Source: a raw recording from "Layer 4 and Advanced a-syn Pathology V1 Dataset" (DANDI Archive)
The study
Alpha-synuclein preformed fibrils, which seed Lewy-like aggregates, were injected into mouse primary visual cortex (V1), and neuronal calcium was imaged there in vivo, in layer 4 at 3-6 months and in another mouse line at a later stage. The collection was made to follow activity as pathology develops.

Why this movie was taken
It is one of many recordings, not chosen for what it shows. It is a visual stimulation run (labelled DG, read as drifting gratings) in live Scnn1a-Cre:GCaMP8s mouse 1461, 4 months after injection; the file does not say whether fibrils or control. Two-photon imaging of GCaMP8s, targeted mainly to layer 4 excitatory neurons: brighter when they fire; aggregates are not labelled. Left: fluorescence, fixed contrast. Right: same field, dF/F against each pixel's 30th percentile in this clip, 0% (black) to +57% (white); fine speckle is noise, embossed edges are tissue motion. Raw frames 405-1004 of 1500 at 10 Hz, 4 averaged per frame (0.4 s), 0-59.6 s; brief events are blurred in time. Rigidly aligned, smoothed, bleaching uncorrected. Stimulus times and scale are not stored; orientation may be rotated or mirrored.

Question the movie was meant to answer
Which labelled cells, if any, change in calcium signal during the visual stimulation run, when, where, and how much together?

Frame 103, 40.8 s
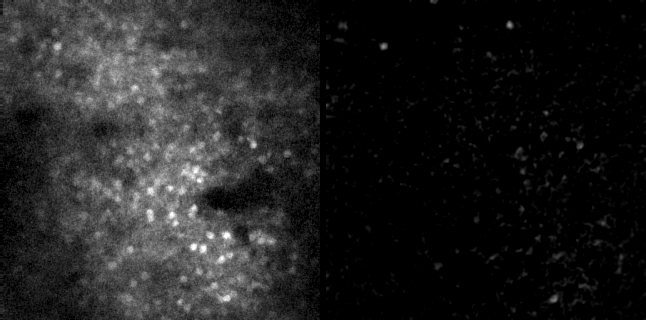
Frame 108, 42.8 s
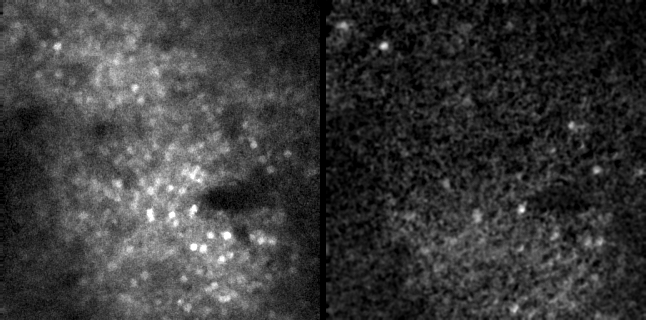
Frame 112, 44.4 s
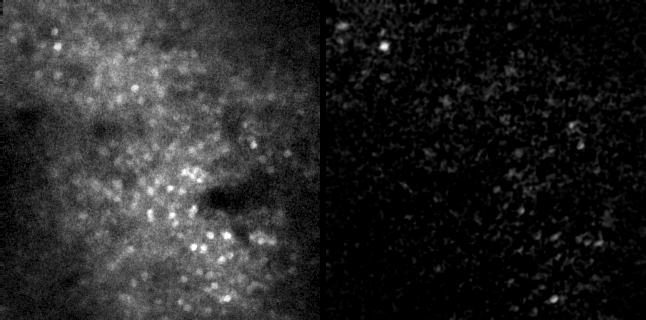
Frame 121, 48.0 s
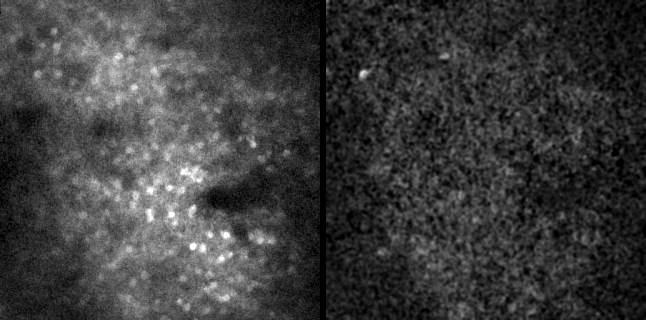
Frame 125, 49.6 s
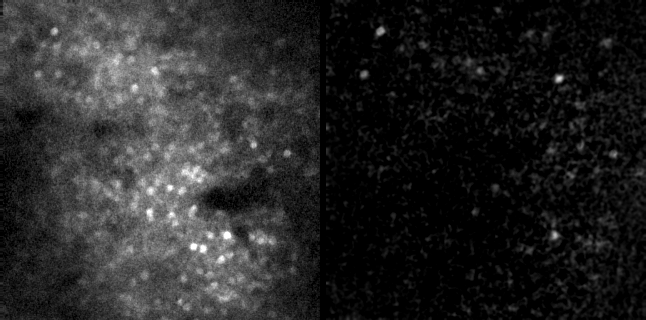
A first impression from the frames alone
The shared signal repeatedly clears last beyond the gap, as if it moved across the field. Frames: haze is concentrated below or away from the gap at 42.8 and 54.4 s, then remains mostly on the far side around and beyond the gap at 44.4 and 56.8 s. Similar far-side remnants follow at 40.8, 49.6 and 52.8 s. The notes mention uneven clearing but not a repeated order. Inference: a travelling cortical wave, retinotopic delay in a drifting stimulus, or regional differences in neuropil decay. Early in the clip (0.4 s) the gap side cleared first, so the order may have changed. Uneven baselines or tissue tilt could mimic it.

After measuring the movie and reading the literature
Haze beyond the gap does not clear last
In this mouse's visual cortex the background glow dims on both sides of the field at about the same time in 16 of 16 dimmings taken together, so the leftover glow beyond the gap is a lasting side-to-side difference, not a wave that ends there.

Tests not run come first: the movie averages four raw frames, so 10 Hz latencies, scan-time correction and very fast waves are out of reach, and stimulus times and a retinotopic map are not supplied.

The haze is mostly neuropil, the unresolved fibres between labelled cells. With cell bodies masked, one time course explains 88% of the variance across 64 tiles.

The reader's impression has a basis. Between frames 100 and 145 the right side is brighter than the left, relative to baseline, in 15 of 19 falling frames. But it is also brighter in 13 of 20 rising frames, by the same amount (1.94 and 2.03%, p=0.94), and after slow detrending in 11 of 19. It is a lasting side-to-side difference, not a feature of clearing. Scaling each of 16 dimmings, the right reaches half-decay later in 9, by -4 ms on average (SEM 42); tiles around and beyond the gap do so in 9, by +1 ms. The same measure recovers injected delays of 100, 200 and 400 ms.

Some results lean the other way. The reader's five frames are more right-sided than the other falling frames in the window (p=0.07). In the first half of the clip the displayed difference is higher in falling frames (p=0.03, uncorrected), though the right leads in only 9 of 32 of them. The broadband lag, 20 ms, excludes zero (CI 8 to 60), but the estimator returns 12 ms when none is injected.

The cause of the side-to-side difference is untested. Drift gives 23% of its variance. Its spatial pattern resembles that in the spontaneous run of this mouse (r=0.88), so gratings are not needed; regional activity, tilt and axial motion remain. Display clipping, which I first suspected, is not supported. Averaging could hide a fast wave but would not create this order.

None of five other movies shows right-side-last clearing; two show the reverse.

One side result remains. The haze repeats every 4 s, the best of the 20 periods tried in the main movie (Rayleigh z 8.5). In the other grating runs it is strong in 1 of 4 (12.7), weak in 3 (2.5 to 3.1), and it is 0.4 in the spontaneous run. A stimulus-paced response is likely but inferred. Within that cycle the lower field leads the upper by 279 ms here, while the other strongly locked movie has the opposite sign; both halves of the field dip in the same time bin and scan time could add up to 100 ms, so this is not shown to be propagation.

Coherent neuropil under gratings is already known in mouse V1 (PMC5519560). No paper for this dataset was found, and the injection is unknown, so nothing here bears on fibril pathology.

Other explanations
Travelling wave ending beyond the gap: about 3%. Against: 9 of 16 cycles, mean -4 ms; injected 100 ms waves are recovered. A crossing of tens of ms cannot be tested at 0.4 s per frame.
Drifting-stimulus or retinotopic delay as the cause of the right-last order: about 5%. For: the lower field leads the upper by 279 ms at 0.25 Hz (CI 165 to 435). Against: that gradient is vertical; left-right is 51 ms (CI -176 to 233), a wide interval that does not rule out 200 ms at this one frequency.
Regional difference in decay: about 2%; half-decay equal.
Tilt or axial movement producing the left-right fluctuation: about 10%; in-plane shift correlates with PC1-3 at |r| 0.23 or less, axial movement not measurable.
Display clipping producing the order: not supported. The displayed right-left difference is not larger in dim falling frames (-0.02%) than in bright ones (+0.55%); I withdraw that part of my first explanation.

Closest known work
Nearest: PMC5519560 (opened, keyword passages). Mouse V1 layer 2/3 neuropil under moving gratings is strongly modulated and coherent across the field, correlation falling about 11% at 200 um. Same: field-wide neuropil with gentle spatial change. Differs: layer 2/3, OGB/GCaMP6s, no fibrils; no clearing order in the passages read. Left as new: nothing established.
PMC9376099 (opened, passages): visually evoked waves at 3-6 and 30-50 Hz, 0.11 and 0.8 m/s, wavelength about 12 mm; too fast and large for this movie.
PMC8643497 (opened, passages): striatal fibril seeding raises activity and whisking-linked synchrony of layer 2/3 somatosensory cells; no propagation in the passages read.
PMC3405032 (abstract only): grating-evoked waves from area 18 to 17 in cat.
PMC4922613 (abstract only): global and local haemodynamic signals in mouse visual cortex.

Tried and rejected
Tests that could not be run: raw 10 Hz latency, scan-time correction, retinotopic comparison, alignment to stimuli, axial motion.
Rejected: sudden light or detector steps (row and column residual steps alike, 99.9th percentile/SD 3.49 and 3.47); purely additive light leak (shared amplitude scales with baseline, r=0.97), which does not separate neural signal from focus change. Sharpness tracks PC1 (r=0.76) but is divided by brightness, so not used; focus change is therefore not excluded. Lag maps repeat between thirds of the main movie (r 0.57 to 0.80) but stay within 39 ms, mainly vertical, where scan time matters.

